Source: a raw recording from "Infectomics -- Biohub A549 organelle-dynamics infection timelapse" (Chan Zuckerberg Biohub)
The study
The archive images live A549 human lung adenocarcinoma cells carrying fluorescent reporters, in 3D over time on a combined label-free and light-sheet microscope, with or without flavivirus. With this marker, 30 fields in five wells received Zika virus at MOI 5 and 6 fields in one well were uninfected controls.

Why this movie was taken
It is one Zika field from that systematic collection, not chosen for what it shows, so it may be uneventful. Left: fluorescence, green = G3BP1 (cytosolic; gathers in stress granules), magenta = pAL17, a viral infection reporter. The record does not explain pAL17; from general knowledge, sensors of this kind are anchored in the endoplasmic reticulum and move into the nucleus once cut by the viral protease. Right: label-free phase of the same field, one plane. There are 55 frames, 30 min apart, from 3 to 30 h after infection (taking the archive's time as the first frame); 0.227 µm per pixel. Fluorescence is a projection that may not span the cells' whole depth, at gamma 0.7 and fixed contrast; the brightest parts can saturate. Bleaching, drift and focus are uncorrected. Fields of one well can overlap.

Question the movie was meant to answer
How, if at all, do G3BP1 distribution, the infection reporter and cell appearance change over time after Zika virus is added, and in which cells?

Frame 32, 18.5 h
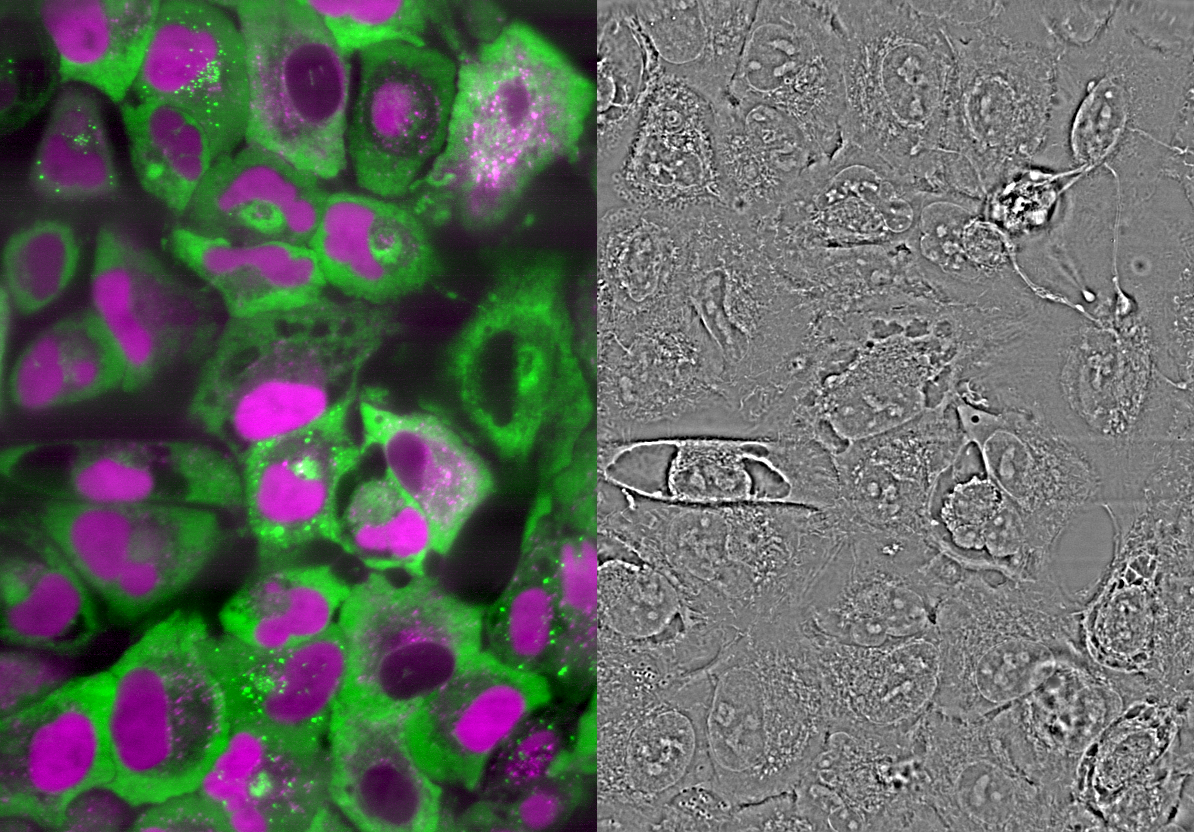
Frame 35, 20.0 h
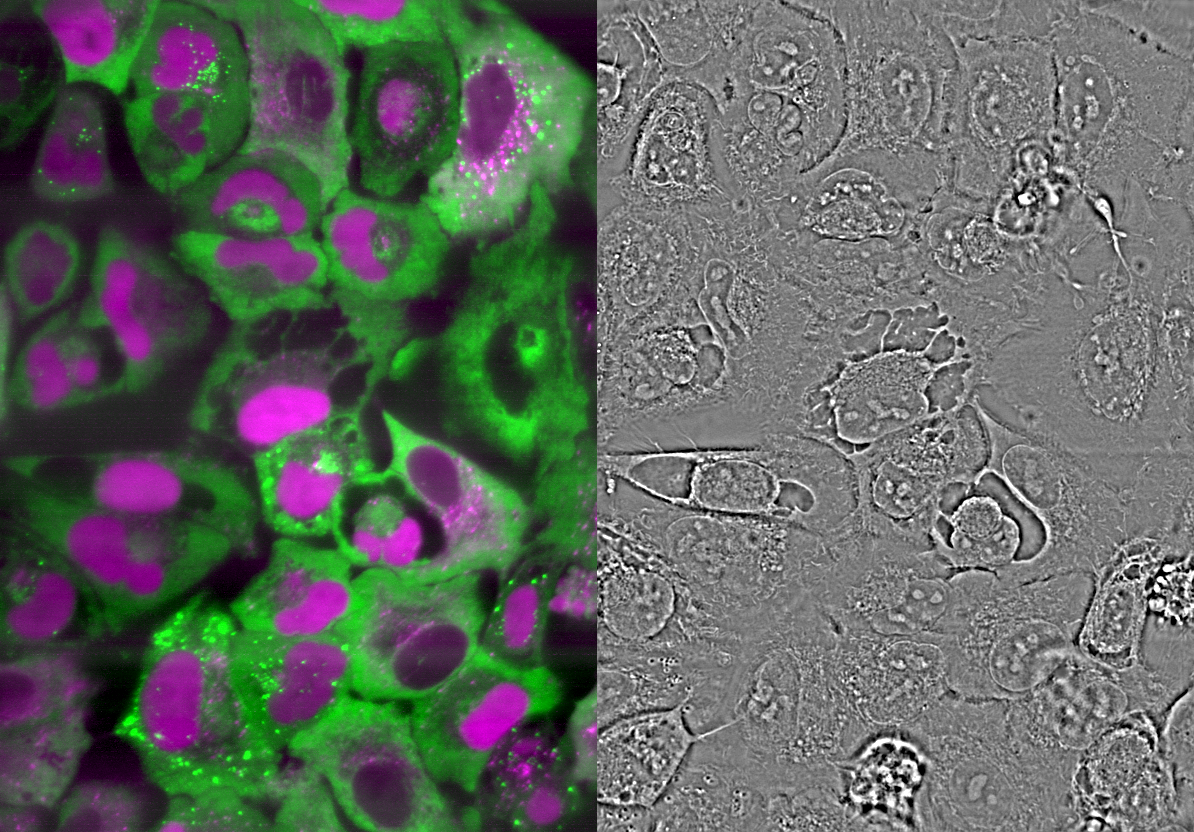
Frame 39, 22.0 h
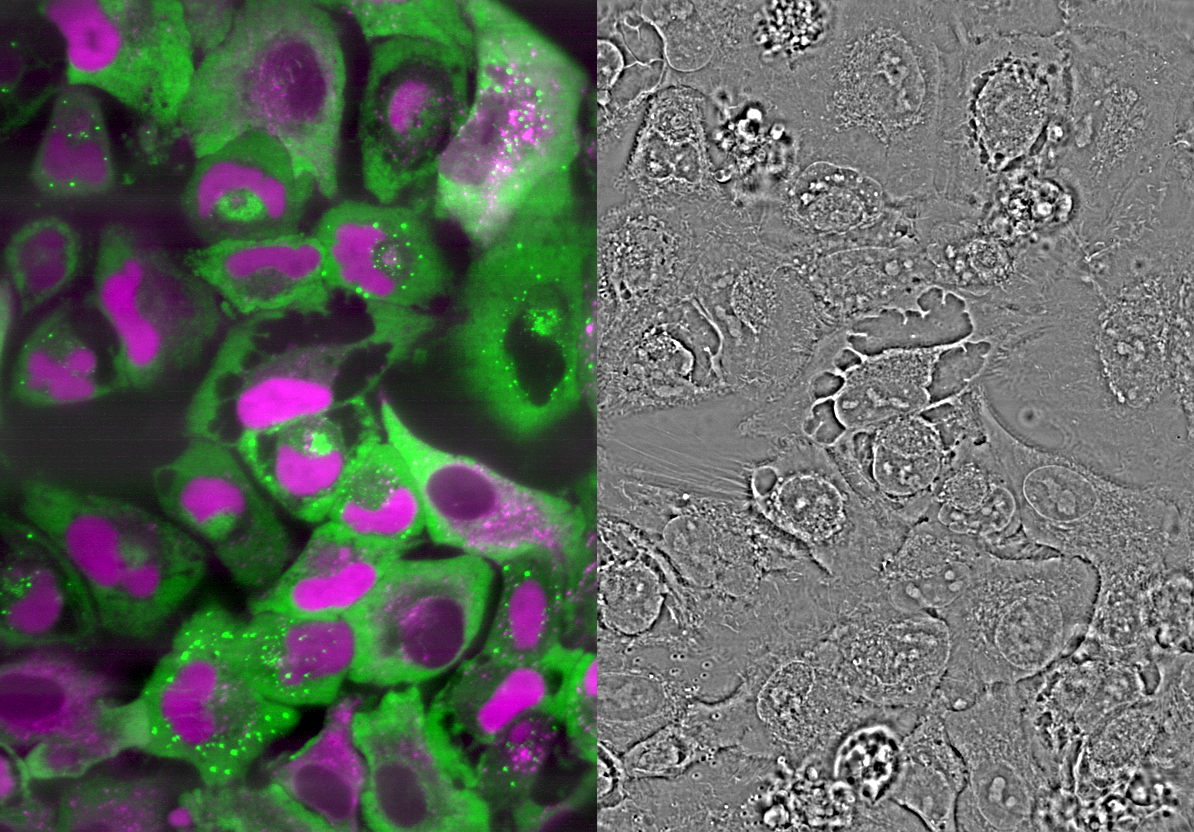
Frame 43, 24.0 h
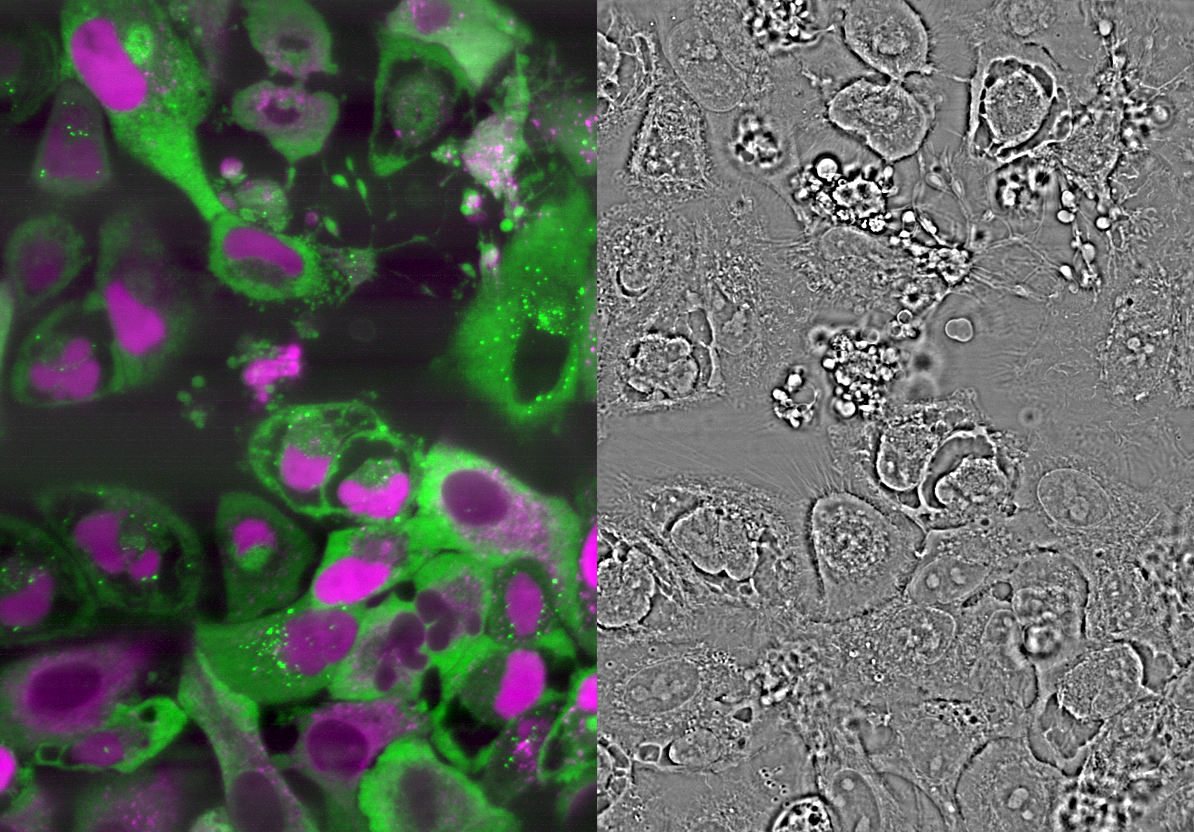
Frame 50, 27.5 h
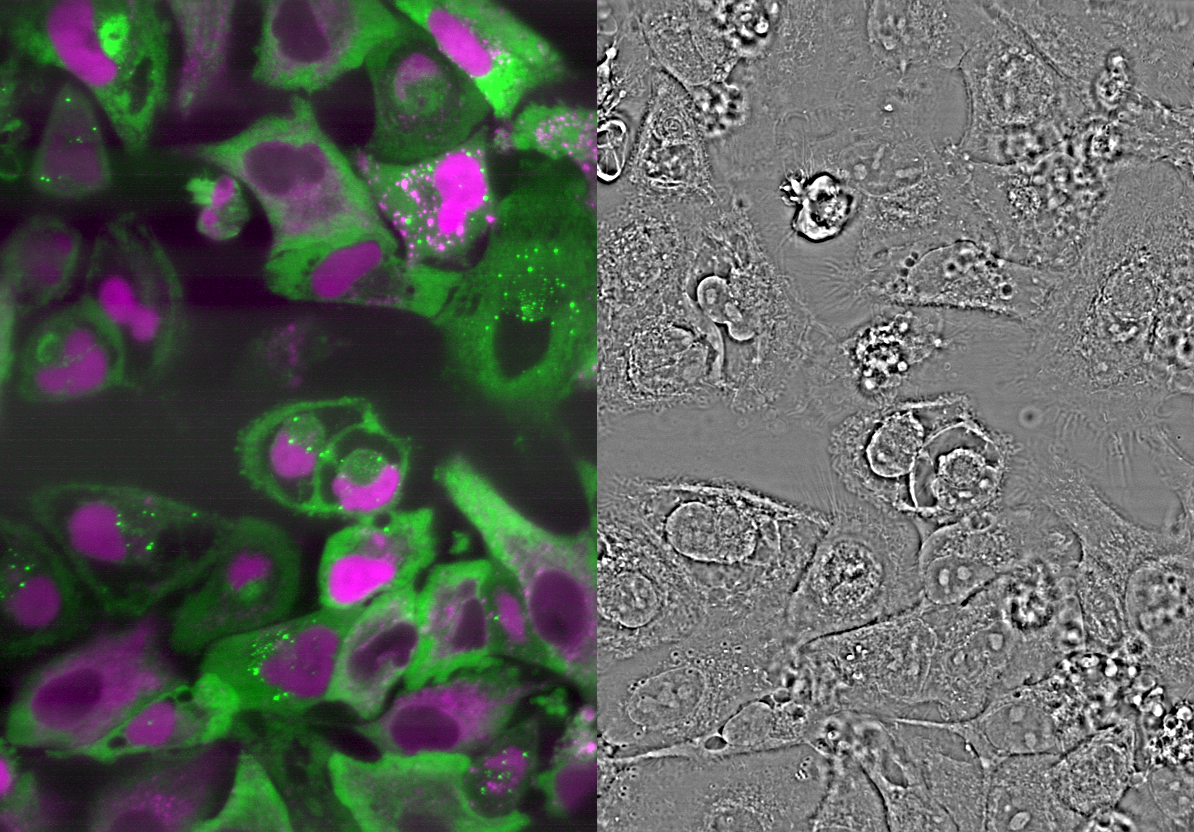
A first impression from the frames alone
A juxtanuclear G3BP1 ring breaks into puncta that remain clustered at the same site for hours. Seen: G3BP1 gathers beside the dark nucleus by 17.5 h and becomes ring-like by 19.0-20.0 h. Fine granules appear throughout the cell at 20.5 h while the ring is still present, and by 21.5-22.0 h the ring has become a cluster of fine puncta. From 23.0 to 30.0 h puncta stay densest by the nucleus, near the former ring, while others lie scattered. Inference: the ring may be a persistent scaffold, perhaps replication membranes, whose G3BP1 coat changes state, with distant granules forming independently rather than all being shed from it. Clustering at the centrosome is the main alternative. This gives a geometric test of patch-granule interconversion.

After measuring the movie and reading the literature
Stress-protein ring beside the nucleus becomes granules
In three of twenty hand-picked cells filmed after Zika virus was added, a stress-granule protein first gathered as a smooth patch or ring beside the nucleus and then turned grainy at that spot, but what the patch is was not tested.

The identity of the structure was not testable here: these movies carry no viral-protein, ER or centrosome marker, and no FRAP. What follows is a seen sequence with an inferred cause.

Cells in these wells received Zika virus; G3BP1 nucleates stress granules. In one large cell with almost no infection reporter, a first reader saw a G3BP1 ring beside the nucleus break into puncta that stayed there. That sequence is real. The patch is visible at 17.5 h and develops a dark centre, hole/rim falling from 0.82 to 0.35 by 20.0 h. Its peak reaches 3.3 times cytosol at 20.5 h and drops to 2.05 at 21.0 h as the site turns grainy. Puncta are then denser there than elsewhere in 19 of 19 frames to 30 h, p<0.05 in 14, against a null that ignores general perinuclear preference. The site swings about 70 degrees around the nucleus before 21 h, then holds for nine hours.

Distant granules jump from 1 to 20 at 20.5 h, one frame before the ring collapses, and do not gain signal in the collapse interval (396 to 364 units against a loss of about 800). They do gain later (597 at 27.5 h), and the patch partly rebounds. This favours independent formation in this cell, at 30-min resolution. Where the lost signal went is not shown. Field drift and brightness change are excluded. The projection may omit depth, so a local slab shift could explain part of the dimming, less easily the persistent puncta.

The clear sequence appears in 3 of 20 hand-picked crops from four infected fields: the focal cell and one reporter-positive cell each in D5 and C6. Two uninfected fields, both from one well, show none in sampled frames. Details differ: distant granules come first in 2 of 3 (not D5), and brightness collapses cleanly in 1 of 3. Other cells keep smooth bodies, granulate first, or become smooth again.

My explanation (inference, about 45%) is that G3BP1 gathers at or beside the viral perinuclear compartment and turns punctate when the whole cell enters a granule-forming state. Published work places G3BP1 with dsRNA and replication complexes and shows Zika compartments converging at the nucleus. Against it, G3BP1 was not enriched in Zika replication organelles in RNase L-knockout A549 cells. Because RNase L drives small round G3BP1 bodies, the puncta may not be canonical stress granules. A centrosomal accumulation is the main rival.

No paper accompanies the record. The nearest opened paper is PMC6613768; only the live order in three cells is left as new, and one relevant A549 paper could not be opened.

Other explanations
1. Pericentrosomal or aggresome-like G3BP1 accumulation, infection-induced or not. For: juxtanuclear position, dented nucleus. Against: none seen in two control fields (one well). No pericentrin marker; untested. About 25%.
2. Ordinary stress granules or RNase L bodies simply densest near the nucleus, the earlier ring unrelated. For: granules occur cell-wide; in other crops granules come before or with the patch (e.g. main 200,80 and 280,680); my clustering null did not allow for perinuclear preference. Against: puncta occupy the former patch in 3 cells. About 20%.
3. Projection or focus shift. For: texture change at frames 36-37, partial rebound of patch signal. Against: no field-wide change; ring and fine granules coexist in frame 36; similar sequences at other times in two other wells. About 7%.
4. Distant granules shed from the ring. Against: in the focal cell they precede collapse and gain no signal in that interval. Shedding between frames, or later uptake (distant signal 597 at 27.5 h), is not excluded. About 3%.

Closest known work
NEAREST: PMC6613768 (opened, passages): Zika, fixed cells; G3BP1 strongly colocalizes with dsRNA, partly with NS5 and with envelope, and co-sediments with replication complexes. Same: G3BP1 drawn to viral sites. Left as new: only the live order, smooth patch or ring then in-place puncta, in 3 cells.
PMC10830107 (opened): A549 RNase L-KO, 24 h; 10% of Zika-infected cells have stress granules, which lack viral RNA; G3BP1 NOT enriched in replication organelles. Conflicts with the simple replication-coat reading.
PMC7008361 (opened, passages): dsRNA gives small round G3BP1 bodies via RNase L in A549/U-2 OS; pateamine-induced granules shrink to such bodies. Same: small round puncta, live imaging. Differs: no virus compartment.
PMC10754076 (opened, passages): live ER imaging of Zika compartments converging at the nucleus in HeLa; no G3BP1 in passages read.
PMC5531678 (opened, passages): TIAR concentrates perinuclearly with Zika RNA and NS1 in Vero; cites Japanese encephalitis core sequestering G3BP1 perinuclearly.
PMC13387004 (opened, passages): hepatitis C; G3BP1 joins lipid-droplet rings hours after Core, and cells can still make stress granules. Closest ring analogue; different virus and structure.
PMC5225315 (opened, passages): flavivirus stress responses in Huh7; no ring-to-puncta in passages read.
PMC5533921 (Hou 2017, A549): could not be opened; a gap in the novelty check.

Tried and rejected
- Automatic juxtanuclear-blob detector: fires on granules, edges and control texture (controls 7-23 per frame), so it cannot count patches; no unbiased frequency exists.
- Whole-field spot counts: controls about 44-122 from texture, infected peaks 201-349; a contrast only, not per cell.
- Ring material moving into distant granules: not supported in the collapse interval. Moving to cytosol: not shown.
- A shared insult at 20.5 h: not supported; granule onset in sampled main-movie cells ranges from about frame 18 to 36.
- Nuclear segmentation failed in frames 26-28 (angle jumps); not used.
- One-way or general conversion: not supported. Main (265,190) goes patch, speckle, patch/ring; C5 (140,120) and main (90,60) keep smooth bodies for many hours.
- Distant-first order and brightness collapse as general features: failed in D5, and collapse also in C6.

